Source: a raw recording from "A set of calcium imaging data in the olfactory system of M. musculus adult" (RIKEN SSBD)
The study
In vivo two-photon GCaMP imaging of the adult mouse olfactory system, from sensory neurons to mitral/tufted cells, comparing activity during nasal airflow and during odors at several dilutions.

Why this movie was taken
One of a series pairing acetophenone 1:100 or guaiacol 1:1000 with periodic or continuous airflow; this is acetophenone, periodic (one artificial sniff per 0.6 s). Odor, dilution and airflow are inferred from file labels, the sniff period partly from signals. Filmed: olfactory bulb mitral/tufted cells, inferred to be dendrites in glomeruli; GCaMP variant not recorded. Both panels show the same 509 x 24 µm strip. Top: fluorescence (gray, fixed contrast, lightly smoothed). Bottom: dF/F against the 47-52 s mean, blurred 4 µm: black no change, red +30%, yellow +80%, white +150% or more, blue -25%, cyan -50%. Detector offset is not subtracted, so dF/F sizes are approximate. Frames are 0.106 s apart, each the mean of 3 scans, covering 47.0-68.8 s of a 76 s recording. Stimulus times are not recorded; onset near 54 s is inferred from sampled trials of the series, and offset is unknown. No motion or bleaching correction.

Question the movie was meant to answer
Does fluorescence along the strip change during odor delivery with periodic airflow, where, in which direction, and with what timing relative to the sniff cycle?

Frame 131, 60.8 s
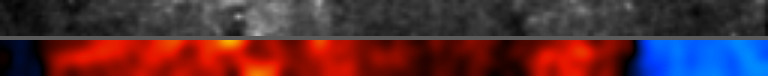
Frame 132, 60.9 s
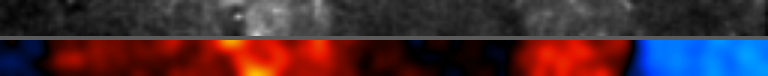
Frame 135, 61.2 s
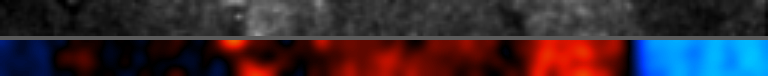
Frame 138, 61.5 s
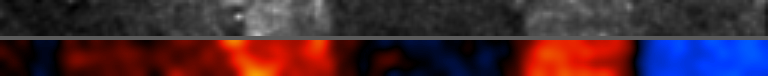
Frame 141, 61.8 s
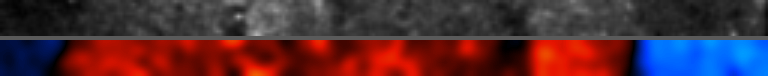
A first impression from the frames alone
One glomerulus skips sniffs after odor and recovers stepwise while another answers the same sniffs. Seen: at 60.7-61.3 s, when the far-end tufts should pulse, they sink to about 33-42% below their mean, whereas the airflow territory pulses on schedule. Far-end rises return weakly at 61.4 s, reach about 10% at 62.0 s and about 27% by 62.6 s. The sniff phase is unbroken, so lost airflow is unlikely. Inference: the sensory neurons may be refractory after combined odor and airflow drive, their terminals may be inhibited presynaptically, or the tufts may be inhibited. Losing a mechanically or airflow-driven response specifically after odor suggests that the two inputs share an adapting step.

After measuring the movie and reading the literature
After an odor, one glomerulus misses a sniff
In the mouse olfactory bulb, in both recordings of one odor, one unit that normally answers every puff of air through the nose gave no detectable answer to the first puff after the odor ended, then regained its full answer over the next three or four puffs, while a neighbouring unit kept answering with smaller pulses; the cause is untested.

What could not be tested comes first: there was no odor-free trial, nasal pressure trace or sensory-axon recording, so the cause of this gap is open.

What is seen is firm but narrow. One territory at the far end of the strip pulses with every artificial sniff before odor. In 2 of 2 acetophenone trials with periodic airflow, the first sniff after the odor evokes nothing there (0.04 and 0.03 of normal), the second about a third, the third about four fifths, and the fourth is near normal. Eleven pre-odor sniffs in each trial vary by only about 5%. The airflow territory pulses on schedule at those same sniffs, so air was still moving. Every part of the far-end territory shows the gap, there are no repeated frames, and the averaging of scans still leaves five or six frames per sniff.

Two parts of the first description change. The sinking below the mean is calcium signal decaying to its floor when a pulse is missed; the same decay fits ordinary sniffs. And the airflow territory is affected: its pulses fall to roughly half to two thirds of normal and stay there after the far end recovers.

At the last odor sniff the far-end response is full-sized, so the pathway is not simply exhausted. In continuous airflow, the same territory also drops below its earlier steady level after acetophenone. With guaiacol and periodic airflow it goes silent during the odor and regains its pulses gradually afterwards.

Adaptation of this glomerulus's sensory neurons would explain the gap and its graded recovery, and published work places related odor habituation in the periphery (PMC4585128). Three measurements count against strong drive as a sufficient cause. A second territory, strongly driven by acetophenone, gives larger airflow pulses than normal right after odor and loses them only seconds later. A third keeps its pulses in one trial and not the other. And guaiacol silences the far end without raising it above its ordinary airflow peak. Inhibition within the bulb is therefore nearly as likely (40% against 45%), and the two may act together. A step shared by odor and airflow is possible but not shown.

The nearest paper opened concerns odor responses lowered for minutes after 30 s of odor. What remains new is a clean-air response lost for one sniff and regained within four. I found no report of this in the passages read, but the probable source paper (Iwata et al. 2017) could not be read, and the file name suggests that this series belongs to its Figure 8 or S8. The deciding test is sensory-axon imaging in this glomerulus across odor offset, with nasal pressure recorded.

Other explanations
1. Inhibition inside the bulb, on sensory terminals or on the tufts, from this or other glomeruli. About 40%. For: FE falls silent in guaiacol without extra excitation of its own; R2 and AF are elevated as FE is silent; only one territory is affected; recovery takes 1-2 s. Against: R2 stays high after FE recovers, and the guaiacol silence outlasts the odor by seconds. A mixture with adaptation is possible.
2. Residual odor blocking FE's receptors during clearance. About 8%. For: clearance could take a few sniffs, and guaiacol silences FE with no extra peak. Against: acetophenone excites FE in continuous flow.
3. Changed airflow when the odor valve closes. About 5%. For: AF pulses shrink and there is no pressure trace. Against: AF stays reduced after FE recovers, M pulses are larger at those sniffs, and R2's are near normal.
4. Imaging artefact. About 1%. Two trials, all six sub-blocks, full recovery, neighbours bright in the same frames.
5. Indicator undershoot with no change in activity. About 1%. The fall is one exponential to a floor, and undershoot would not erase a pulse.

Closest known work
Nearest opened: PMC4585128 (passages read). Same: glomerular responses fall after odor, attributed to sensory neurons because nerve stimulation is spared. Differs: 30 s odor, probed with odor pulses, recovery in minutes. Left as new: loss of a clean-air response at the first sniff after a roughly 6 s odor, recovering within four sniffs, in one glomerulus.

Others opened, passages only:
- PMC8059884: mitral/tufted suppression goes with reduced glutamate; during odor, not the clean-air response after it.
- PMC8369031 (review): one example neuron attenuated at 2 s and recovered by 4 s; terminal depression is GABA-sensitive. Odor or electrical pairs.
- PMC6597857: artificial inhalation and clean-air responses, analysed only after odor had cleared, so this window was set aside.
- PMC7378796: sniff-locked activity; no such gap in the passages read.
- PMC13116878: airflow-driven basal activity; no odor-offset test in the passages read.
- PMC8127944: the main analyses in the passages read exclude plume onset and offset.

Tried, not open: PMC6666444 (Lecoq 2009) and PMC4299258 (Connelly 2015), known only through citations.

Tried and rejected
- Fluorescence dip as a separate inhibitory event: rejected for the periodic trials; one exponential also predicts normal troughs.
- Lost sniff or clock slip: rejected from AF timing.
- 'The neighbour is unaffected': rejected.
- Every strongly driven territory goes silent: rejected; M does the opposite at first and L is inconsistent.
- Fixed-phase scores for M: misleading, because M pulses arrive late after odor; replaced by a phase-free measure. In that measure the first-sniff values for L and M in 132 (1.61, 3.42) include the tail of the odor response and are not used.
- Guaiacol as a pure post-odor gap: no; silence begins during odor.
- Guaiacol silence following extra-strong excitation: not supported with periodic flow (137 against 140). In continuous flow there is an onset transient (125 and 121, against a pre-odor maximum of 35), but its size is that of an ordinary airflow pulse.
- A guessed paper id was unrelated and ignored.

